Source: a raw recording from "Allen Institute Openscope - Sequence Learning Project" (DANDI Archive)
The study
Head-fixed mice on a running wheel passively watched three 2 s natural movie clips (A, B, C: greyscale close-ups of mice and their surroundings) while a multi-plane two-photon microscope imaged four visual cortical areas at two depths each. It asks whether cortical neurons come to predict a learned sequence, and whether this is common to several areas.

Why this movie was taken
It is one excerpt of many, not chosen for what it shows. It comes from a training session with no earlier A-B-C session on record, about 33 min in, repeats 332-342 of 500 in fixed order, clips back to back. Mouse 703102 (female, 134 days, Cux2-CreERT2;Camk2a-tTA;Ai93) has GCaMP6f in upper-layer excitatory neurons, brighter when a cell fires. The area is lateromedial visual cortex (LM), 265 µm deep. The mouse ran throughout, at about 58-72 cm/s (3 s means). Left: fluorescence, fixed contrast. Right: the same field as dF/F against each pixel's median in this clip, 0% black to +31% white; flickering speckle is noise. 142 frames over 59.32 s, four raw frames averaged in each; smoothed, motion-corrected by the authors; 1.2 µm pixels. The median baseline hides steady activity.

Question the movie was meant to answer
Which cells in this field change in brightness, when, and is there any relation to the clips?

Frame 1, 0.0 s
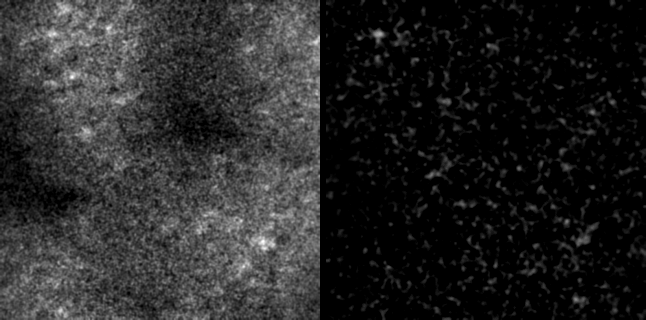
The field holds upper-layer excitatory neurons of area LM, a higher visual area that in mice receives strong input from primary visual cortex and sends feedback to it. When one of these cells fires, calcium enters through voltage-gated channels and binds GCaMP6f; brightness climbs within about a hundred milliseconds and decays over several hundred, so each frame (about 0.4 s) pools spikes rather than resolving them. A 6 s A-B-C cycle spans roughly 14 frames. A cell driven by one clip should recur at that interval; a cell anticipating a clip should brighten before it. After more than 330 repeats the order is familiar within this session, and adaptation may already have weakened responses. Steady fast running suggests an aroused cortex. In other work running raises activity in primary visual cortex, but the sign of its effect varies among higher visual areas (PMC8967903), so its effect here cannot be assumed.

At this moment, late in clip C, the population is mostly near its own baseline. A small patch in the upper left stands modestly above its median, probably one cell body or part of one, with weaker clusters near the lower right that barely exceed the speckle. The raw image shows a few bright, soma-sized spots in diffuse neuropil, meaning high resting fluorescence or sustained firing. The broad dark zones are probably shadows of overlying blood vessels, where activity would be harder to detect.

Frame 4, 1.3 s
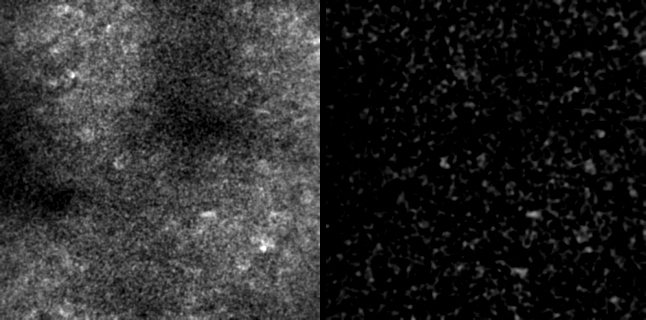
Activity in this patch of LM is sparse and shifting as the screen changes from clip C to clip A at 0.7 s, with different neurons above baseline from one moment to the next. The upper-left patch falls back within one frame, which fits a brief burst whose calcium was already clearing, though noise could look the same. The whole field dims at 0.4 s and brightens diffusely at 0.8 s, just as clip A begins. The rise is about as large over the dark vessel shadows as over the brightest tissue, so light from the screen reaching the detector explains it better than neuropil firing does, and it is not good evidence of a population response.

The best candidate for real firing is a compact, elongated spot in the lower centre-right. It emerges at 0.8 s and is clearer at 1.3 s in both raw fluorescence and dF/F, so it is probably a soma or thick process loading with calcium. A weaker rise left of centre coincides with a faint soma-sized spot in the raw image. Both are brightest about 0.6 s into clip A, but a single presentation cannot show that the clip drove them.

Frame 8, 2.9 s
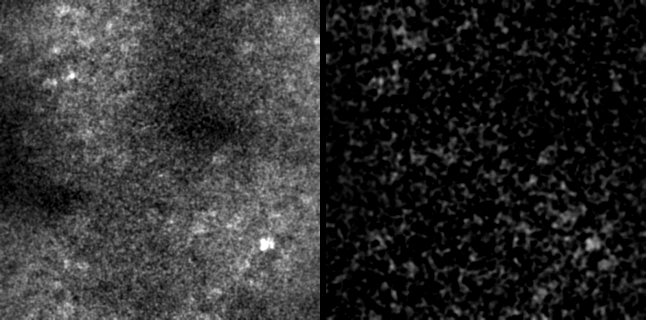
Several neurons in this LM patch fire one after another during clip A rather than together. A compact cell near the upper right corner brightens at 1.7 s and is gone by 2.1 s, when an upper-left cell flares; that one is nearly back to baseline at 2.5 s. Rises this short fit a few spikes and GCaMP6f's fast decay, though a brief shift in depth could mimic a one-frame flash.

The strongest case for firing is the lower-right soma, already among the brightest in the raw image. It rises at 1.7-2.1 s, peaks at 2.5 s at about 15% above its baseline relative to its surroundings, and is fading at 2.9 s, as expected if a burst of spikes loads calcium that is then pumped out. Its high resting signal suggests it is often active or rich in indicator.

The elongated spot seen at 1.3 s vanished by 1.7 s, so it is a weaker candidate. The faint, widespread rise at 2.9 s comes as clip B begins at 2.8 s and is probably screen light, at least in part. The soma's burst falls late in clip A, but with less than one cycle elapsed, clip preference remains untestable.

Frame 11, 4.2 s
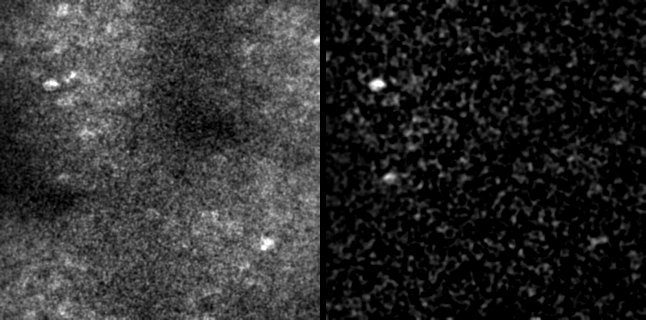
The LM population stays sparse after clip B begins at 2.8 s, but now gives its clearest firing so far, in three neurons one after another. A cell at the lower-left corner brightens at 3.4 s, stays high at 3.8 s and is gone by 4.2 s. An upper-left cell, only faint in the raw image before, jumps to the top of the dF/F scale at 3.8 s, about 1 s into the clip, and is still bright but smaller at 4.2 s. A fast rise and slower fall fits a burst of spikes followed by calcium clearance. The bright spot right beside it barely changes, which argues against a shift in depth. A third cell, below it at the edge of the dark zone, appears only at 4.2 s, so it needs another frame to confirm.

The lower-right soma keeps fading toward its median, as its burst would predict. The field-wide rise at 3.4 s is large even over the vessel shadows, so most of it is probably light from the new clip on the screen; it is somewhat larger over bright tissue, which leaves room for a small neuropil response. If the upper-left cell is driven by clip B, it should fire again near 9.8 s.

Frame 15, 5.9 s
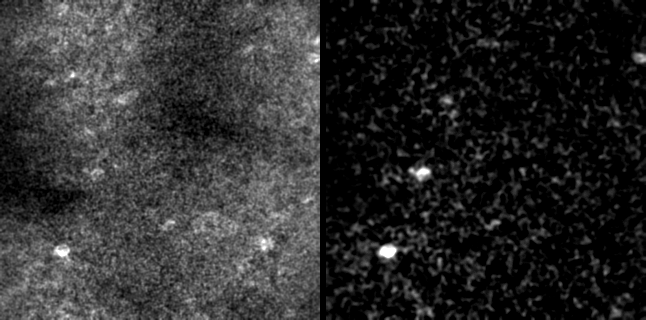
The LM neurons keep taking turns through the change from clip B to clip C at 4.8 s, and at 5.9 s several fire within one frame. The cell at the edge of the dark zone, seen only once before, proves to be a real candidate: it sinks at 4.6 s, is faint at 5.0 s, then peaks strongly at 5.5 s, probably as a second, larger burst about 0.7 s into clip C. By 5.9 s it is near its median, while a separate neuron beside it, a lower-left neuron and one at the upper-right edge rise abruptly. The lower-left cell is now among the brightest in raw fluorescence, implying several spikes rather than noise.

The upper-left neuron is back near baseline at 4.6 s, when the whole field also dims at the end of clip B, so its calcium decay may look a little too fast. The field brightens again at 5.0 s as clip C begins, equally over shadows and tissue, again like screen light. The near-simultaneous rises at 5.9 s could reflect shared visual input, about 1.1 s into clip C. Sideways displacement is unlikely because the other bright spots stay put; a depth shift is not excluded by one frame. If clip-locked, the 5.9 s group should return near 11.9 s.

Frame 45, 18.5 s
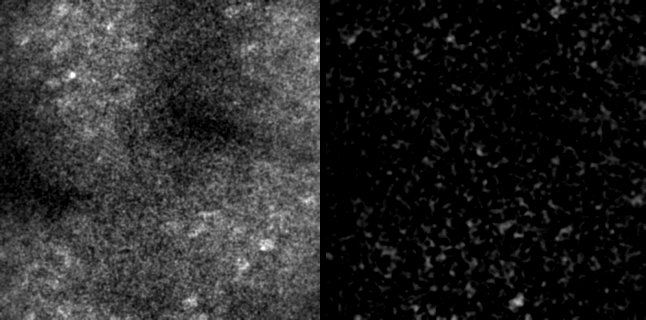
The LM patch is still sparse, with mostly silent neurons and brief bursts, but two upper-left neurons give the first hint of clip timing. The first, which fired at 3.8 s, stays silent around 9.8 s, failing its predicted response to clip B. At 15.6 s, 0.7 s into the next clip B, it saturates the dF/F scale together with a lower neighbour about 24 µm away. By 16.4 s the first has nearly gone and the neighbour, which peaks slightly later, is fading, as expected for bursts followed by calcium clearance. The steady bright spot beside them barely changes, so a depth shift is unlikely. The first cell also rose to about half that height at 6.7-7.2 s, early in clip A, so its firing is not confined to clip B.

Other cells argue against strict locking. The 5.9 s pair at lower left and beside the dark zone fades over the next second or so, which confirms real calcium transients, while two more central neurons fire at 6.7-8.0 s; none of these bursts recurs near 12-14 s. The lower-right soma rises at 13.5 s, in clip A as before but earlier in it, and misses the intervening clip A. A lower-left neuron, separate from the 3.4 s corner cell, fires at 16.8 s and fades by 17.7 s. At 18.5 s activity is low, except for a lower-edge cell that has strengthened since 17.7 s.

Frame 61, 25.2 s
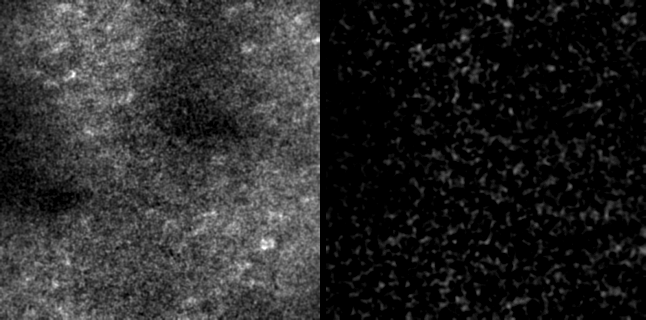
The LM neurons still fire in sparse turns, but the first upper-left cell now makes a stronger case for clip timing. It is at its median at 20.6 s, is already bright at 21.5 s, saturates the dF/F scale at 21.9 s, is weaker at 22.3 s and is back in the background by 23.1 s, while the steady spot beside it hardly changes. Its strong bursts at 3.8, 15.6 and 21.9 s all peak 0.7-1.1 s after clip B begins, although it skipped the clip B at 8.8 s. The lower neighbour that joined it at 15.6 s stays silent this time, so the two do not share every response. Drive by early clip B fits; in a fixed order, a learned prediction made during clip A remains possible.

Other neurons have other timing. At 22.3 s, late in clip B, a third upper-left cell, nearer the upper edge, and the elongated cell in the lower centre-right fire together. The elongated cell also rose late in the previous clip B, at 16.4 s. A lower-left cell is raised from 19.8 to 22.3 s, longer than one brief burst should last, so it probably fired repeatedly. A neuron by the left dark zone peaks at 20.6 s. The lower-right soma does not respond to the clip A at 18.8 s. The lower-edge cell peaks at 19.4 s and again at 24.8 s. The diffuse rise at 23.1 s comes as clip C begins and is equal over shadows and tissue, as screen light would be. By 25.2 s no cell clearly stands out.

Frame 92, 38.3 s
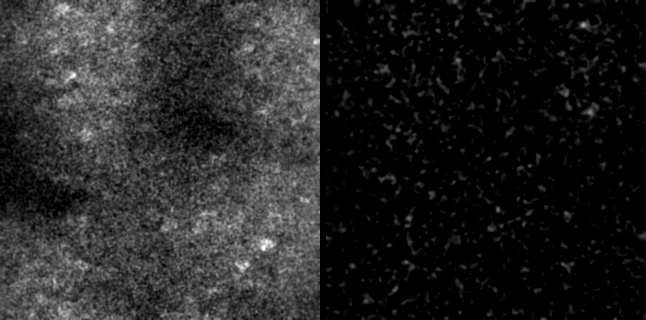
The two upper-left neurons in this LM patch fire again at the predicted point of clip B, which strengthens the case for clip timing. At 27.8 s, about 1 s after clip B begins, the first brightens and its lower neighbour saturates the dF/F scale, staying high at 28.2 s. At the next clip B only the lower neighbour fires, reaching the top of the scale at 33.7 s and fading by 34.5 s, while the first stays near baseline and the steady spot hardly changes. The neighbour's bursts near 16.0, 27.8 and 33.7 s thus share one phase, with a silent repeat among them. Drive by clip B still cannot be told from learned anticipation.

The lower-right soma bursts at 37.4 s, 0.6 s into clip A, and is fading by 38.3 s. That matches its 13.5 s rise four cycles earlier, but it did not respond to the clip A at 18.8, 24.8 or 30.8 s.

Elsewhere a lower-central neuron fires at 26.5 s, just before clip B; the dark-zone cell fires again at 30.7-31.1 s, this time around the start of clip A; and a cell at the upper edge flares at 32.4 s. A flare at the lower edge at 36.2 s lies well to one side of the earlier lower-edge cell, so it is a different structure, and both edge flares are partly cut off by the field border. The diffuse rise at 33.2 s follows clip B's onset and fits screen light. At 38.3 s only weak upper-right candidates stand out.

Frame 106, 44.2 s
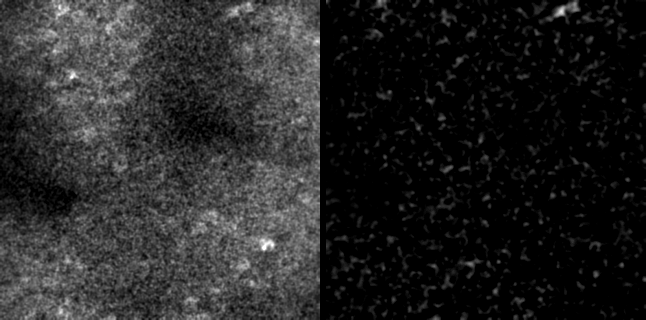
Individual LM neurons keep firing in turn, and several do so near earlier points in the sequence. The lower-right soma rises at 43.3-43.8 s, 0.5-1 s into clip A and almost one cycle after its 37.4 s burst, then falls toward its median by 44.2 s. This supports a link to clip A only modestly, because it has skipped several others.

The lower-edge neuron seen at 18.5 s brightens again from 41.7 s, peaks at 42.9 s and is fading at 43.8 s. Its activity, here and around 19 and 24.8 s, gathers around the change from clip C to clip A. Two neurons at the upper edge, right of centre, also brighten at 42.5 s, just before clip A; one reaches the top of the scale at 43.8 s and is still raised at 44.2 s. It lies far along the edge from the cell that flared at 32.4 s. That earlier cell fires separately, at 38.7-40.0 s around the start of clip B.

One weak upper-right candidate proves real, peaking at 39.1 s, rising again at 40.0 s and gone by 40.4 s, when a separate neighbour peaks. The two upper-left neurons nearly skip this clip B: the first is silent and its lower neighbour rises only weakly at 40.0 s. The cell that saturates at 40.4 s is the third one, nearer the upper edge, which last fired at 22.3 s; both bursts come about 1.5 s into clip B. The diffuse rises at 39.1 and 41.2 s follow the onsets of clips B and C and fit screen light.

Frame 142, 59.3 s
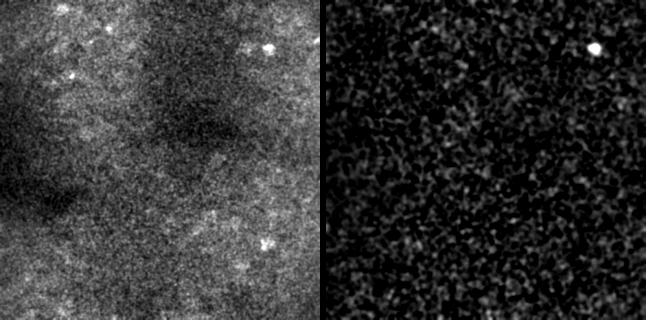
Individual LM neurons still burst in turn, and this last stretch gives mixed support for clip timing. The lower upper-left neuron fires at 51.7-52.2 s, again about 1 s into clip B, with a weak rise in the first one at 51.7 s. Near 45.9 s, in the previous clip B, it is barely raised, and after the last clip B, at 56.8 s, neither gives a clear burst, so the timing is kept but many repeats are skipped.

The lower-right soma rises abruptly at 55.5 s, 0.7 s into clip A, stays up until about 58 s and is near its median by 58.5 s, so repeated spiking that runs into clip B is more likely than one burst. Its onset fits the 13.5, 37.4 and 43.3 s rises, yet the clip A at 48.8 s brought no clear response.

An upper-right neuron saturates at 48.8, 54.7 and 58.9-59.3 s. The first two are about one cycle apart and begin just before clip A, but the third comes only some 4 s later, which weakens locking. The right-hand upper-edge cell seen at 43.8 s flares at 54.7 s, again around the start of clip A. Other bursts occur only once here: a lower-left neuron at 46.3-47.1 s is among the largest in the clip, at about 55% above baseline, and a central neuron peaks at 55.5 s. The diffuse rise at 57.2 s follows the start of clip B and fits screen light for the most part.

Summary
This patch of LM holds upper-layer excitatory neurons whose spikes let in calcium, which GCaMP6f reports as brief brightening. Firing was sparse: most cells stayed near baseline while a few burst in turn, usually fading within about a second. The clearest pattern lies upper left, in two neurons about 24 µm apart. The lower one fires clearly near 16.0, 27.8, 33.7 and 52.2 s and weakly near 40.0 and 45.9 s, each about 1 s after clip B begins, and not near 3.8, 9.8, 21.8 or 57.8 s. The upper one fires at 3.8, 15.6, 21.9 and 27.8 s, also 0.7-1.1 s into clip B, but once in clip A (7.2 s). The lower-right soma rose during clip A near 2.1, 13.5, 37.4, 43.3 and 55.5 s, a looser recurrence. An upper-right neuron burst at 48.8, 54.7 and 59 s, one cycle apart and then too soon. Running stayed fast throughout, so its influence cannot be judged here.

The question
Partly answered. The movie shows which neurons brighten and when, and gives good evidence that a few are tied to the clips. The lower upper-left neuron is locked to early clip B on four of ten repeats clearly and two weakly, with no burst elsewhere. Across the field, small groups of pixels repeat reliably at the true 6 s cycle and none do at four false cycle lengths; a recording of the same mouse with the clips in random order shows none at 6 s either. The upper neighbour (clip B) and the lower-right soma (clip A; 2.9 s frame) are weaker candidates, and the lower-edge cell (18.5 s frame) weaker still. The upper-right cell (59.3 s) is not convincingly locked. Because the order is fixed, a response to clip B cannot be separated from a prediction made during clip A.

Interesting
1. The upper-left neurons keep their timing but vary from saturation to silence, and often not together: the upper one fires in early repeats and the lower one in later ones, with both at 15.6 and 27.8 s. In V1, responses to repeated natural movies also come as well-timed episodes of variable size (PMC8397750). The variability is fairly certain, its cause is not; cortical gain, input or adaptation could do it. Compare response size with pupil, running and population activity across all 500 repeats.

2. The diffuse rises (0.8, 3.4, 23.1, 33.2, 39.1, 41.2, 57.2 s and many others) follow the clip onsets. They are nearly as large over vessel shadows as over bright tissue, and each clip gives much the same profile in another mouse and when the order is random. Screen light reaching the detector is therefore the likeliest main cause, with moderate to high confidence; a small neuropil part is possible. A recording with the laser off would settle it.

3. A few cells fire near clip changes: a faint central neuron brightens around the onset of clip B, sometimes just before it (8.4-8.8, 26.5-26.9 and 50.9 s), and an upper-edge neuron around the onset of clip A (24.8, 36.6, 42.5, 54.7 s). They could respond to the end of one clip or anticipate the next. Confidence is low: the events are small or few, a frame lasts 0.4 s, and in V1 ramping before a sequence was already present before training (PMC10849505). Align single raw frames to onsets, compare early with late repeats, and test the same cells with clip order shuffled.

